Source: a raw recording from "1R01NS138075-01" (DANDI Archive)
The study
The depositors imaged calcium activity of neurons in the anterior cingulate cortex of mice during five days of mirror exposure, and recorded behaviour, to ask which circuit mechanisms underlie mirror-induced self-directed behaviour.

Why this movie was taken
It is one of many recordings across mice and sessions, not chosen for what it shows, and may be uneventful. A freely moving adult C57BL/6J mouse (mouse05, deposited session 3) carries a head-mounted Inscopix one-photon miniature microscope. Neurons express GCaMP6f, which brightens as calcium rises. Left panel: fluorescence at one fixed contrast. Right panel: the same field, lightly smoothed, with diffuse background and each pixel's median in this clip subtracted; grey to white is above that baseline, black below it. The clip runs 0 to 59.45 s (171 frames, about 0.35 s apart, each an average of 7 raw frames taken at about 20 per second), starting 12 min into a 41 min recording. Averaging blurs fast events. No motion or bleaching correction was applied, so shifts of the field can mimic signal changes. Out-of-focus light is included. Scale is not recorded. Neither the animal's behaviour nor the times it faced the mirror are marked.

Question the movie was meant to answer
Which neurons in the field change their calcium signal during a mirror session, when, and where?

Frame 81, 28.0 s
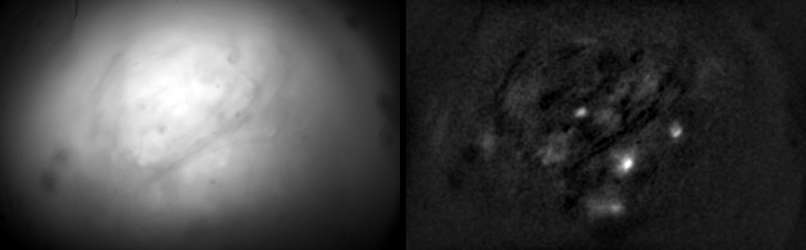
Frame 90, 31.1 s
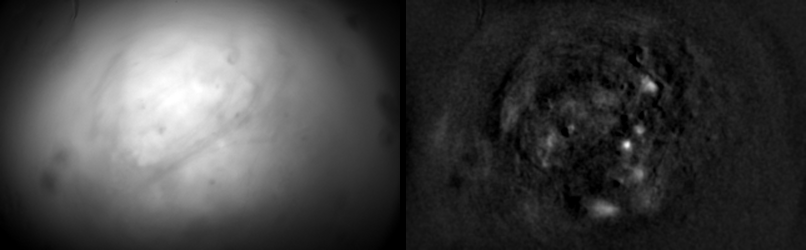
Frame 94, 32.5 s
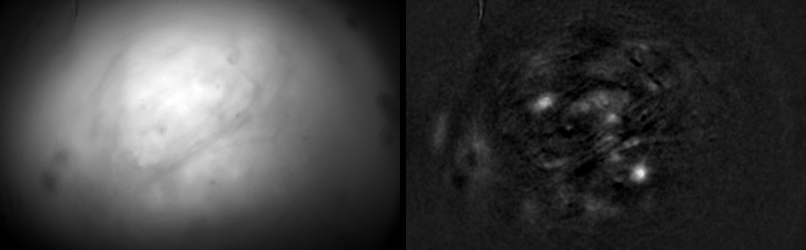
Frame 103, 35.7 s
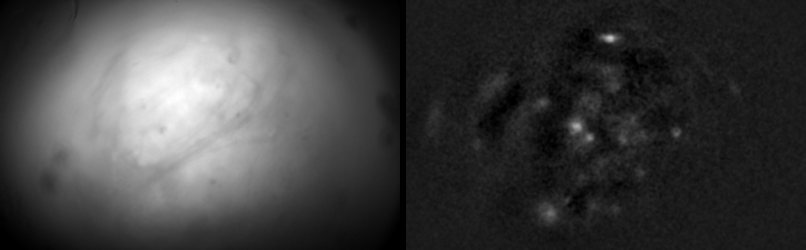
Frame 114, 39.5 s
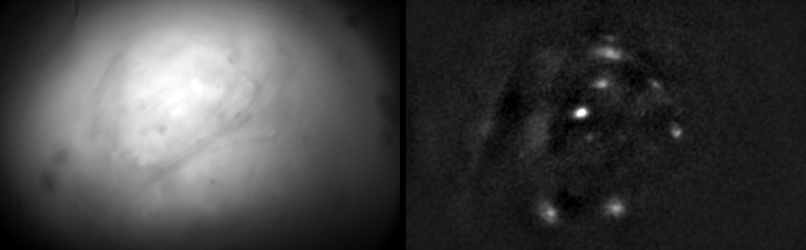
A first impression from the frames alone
Two widely separated neurons are repeatedly active together, twice with a central third cell: a candidate recurring ensemble. Seen: the far-end cell and the compact marginal spot are lit together in three episodes (about 28.0-28.7 s, 38.8-42.3 s, 50-57 s) with quieter gaps between. In the third they stay strong for several seconds and weaken together by 57.0 s. The central neuron is lit with them in the first two episodes but not the third. Around 38-41 s the far-end cell and the central neuron each show two peaks, though their peaks do not match exactly. Inference: the same partners returning would suggest shared input or a functional ensemble. The notes followed these cells separately, and the reported shuffle test concerned how many onsets cluster, not whether the same cells recombine. Three episodes are few, and the far-end cell is also lit without a clear match near 34 s.

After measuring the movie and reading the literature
Two distant brain cells repeatedly brighten together
In one minute of a mouse's mirror session, two well-separated cells in the anterior cingulate cortex brightened together in four bouts, with a third cell joining two of them, but whether this is a lasting partnership or a loose, partly chance overlap cannot be settled from one-minute clips.

First, what could not be tested. Full-length recordings, demixing and behaviour video are unavailable, so neither a mirror link nor a mechanism can be claimed. The count is one pair in one mouse, in three one-minute clips. Matching of onsets came out against repetition: 2 of 8 marginal onsets in the other two sessions, where one is expected (p 0.24).

What is seen: two compact spots, 96 display pixels apart, brighten together in four bouts. Six of seven marginal onsets fall within one frame of a far-cell onset. Their traces correlate at 0.86, against at most 0.31 when shifted. The reader missed the shared bout near 34 s. The cells also part company: the far cell fires alone at 22 s, and around 40-41 s their peaks alternate. So this is not one source seen twice, and the coupling is loose.

The central cell joins two of the four bouts. Over the whole clip its correlation is unremarkable (p 0.15 and 0.22). Before 48 s it exceeds every shift with both partners, and then it drops out. That window was chosen after the fact, so a part-time third member remains possible but weak.

Processing did not create the pair. The unprocessed left panel gives 0.86, and removing brightness, motion and focus proxies leaves 0.84. Averaging to 0.35 s blurs spike timing but cannot create bouts lasting seconds (inference). Excerpting matters more: one minute of 41, and the pair was picked by eye.

Is it more than chance selection? Across the field, the best shifted pair is as good in 6-16% of trials, or 30-79% after sharpening towards spike timing. Onset matching gives 4.8%, one of several tests. The same two cells, located by registration, correlate at 0.41 and 0.35 in two earlier sessions, a joint p of 0.0015 without pair selection, though they rank only at the 95th and 89th percentile of pairs there. Best pairs elsewhere reach 0.77 (session 2) to 0.93.

My judgement: loose shared drive plus selection, 60%; a specific persistent pair, 33%; artefact, 5%. This partly supports recurring co-activity and leaves 'ensemble' untested.

The depositors' paper was not found. The nearest opened paper, PMC8118626, already shows behaviour-linked coactivity in mouse prefrontal cortex; PMC8376248 shows lasting and transient ensembles in visual cortex. What is left as new is a single example.

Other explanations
1. A specific pair relation persisting across sessions (shared input or connection): about 33%. For: r 0.86, 0.41, 0.31-0.35; joint p 0.0015 in the two unselected clips; percentile among distant pairs there 94.8 and 89.4, combined p about 0.03 by hand (Fisher). Against: onset matching there is 2 of 8, p 0.24; field-wide tests here mostly not significant; pairwise structure across matched cells only weakly conserved (matrix r 0.07-0.14, p 0.009-0.16; 4 of 6 comparisons p<0.05).
2. The central cell as a conditional third member: about 12%, overlapping with the above. For: before 48 s it beats every shift with both partners. Against: 2 of 4 bouts, whole-clip p 0.15 and 0.22, post hoc window; before 48 s it correlates equally (0.61) with a lower-left source outside the pair, though there p is 0.056; not testable in other sessions.
3. Artefact (brightness, motion, focus, ghost image): about 5%. Against: regression leaves r 0.84 and the unprocessed panel gives 0.86; each cell is active without the other. Sub-0.5 px defocus cannot be excluded by the proxy.

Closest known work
Nearest: PMC8118626 (opened, passages read). Microendoscopic GCaMP in mouse prefrontal cortex; social behaviour raises correlated activity in specific ensembles beyond activity levels, against shuffled data. Same: frontal cortex, freely behaving mice, coactivity. Differs: 10 wild-type mice, marked behaviour, population classifier, no mirror. Left as new: only one named pair in a mirror session.
PMC8376248 (opened, passages): V1 two-photon; coactivity against circular shifts, ensembles stable up to 46 days or seen in one session only. Differs: visual cortex, large samples.
PMC10942583 (opened, passages): ACC miniscope in social interaction; cerebellum-ACC correlations largely driven by social bouts. Differs: cross-region.
PMC10262506 (opened, passages): ACC imaging in itch; compares neurons with scratching, not with each other.
PMC10558457, PMC13540613: abstracts only.

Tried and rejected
Global brightness, lateral motion and measurable defocus as cause: regression leaves r 0.84. Display processing as cause: unprocessed panel r 0.86. Ghost image: cells dissociate. 'No match at 34 s': wrong. My own first draft called the triple rejected from whole-clip tests; the windowed test shows that was too strong, so it is now conditional. Session 1 central-marginal r 0.51 (p 0.00) and 0.78 (99.6th percentile), and central-far 0.34 (p 0.028), favour the triple, but they are set aside because no central source peak lies within 8 px there and a neighbour probably contaminates them. Neighbour-regressed main r 0.62 probably over-corrects because the neighbour ROI touches the far cell's halo (inference). CNMF-E, full recordings and video: not available.

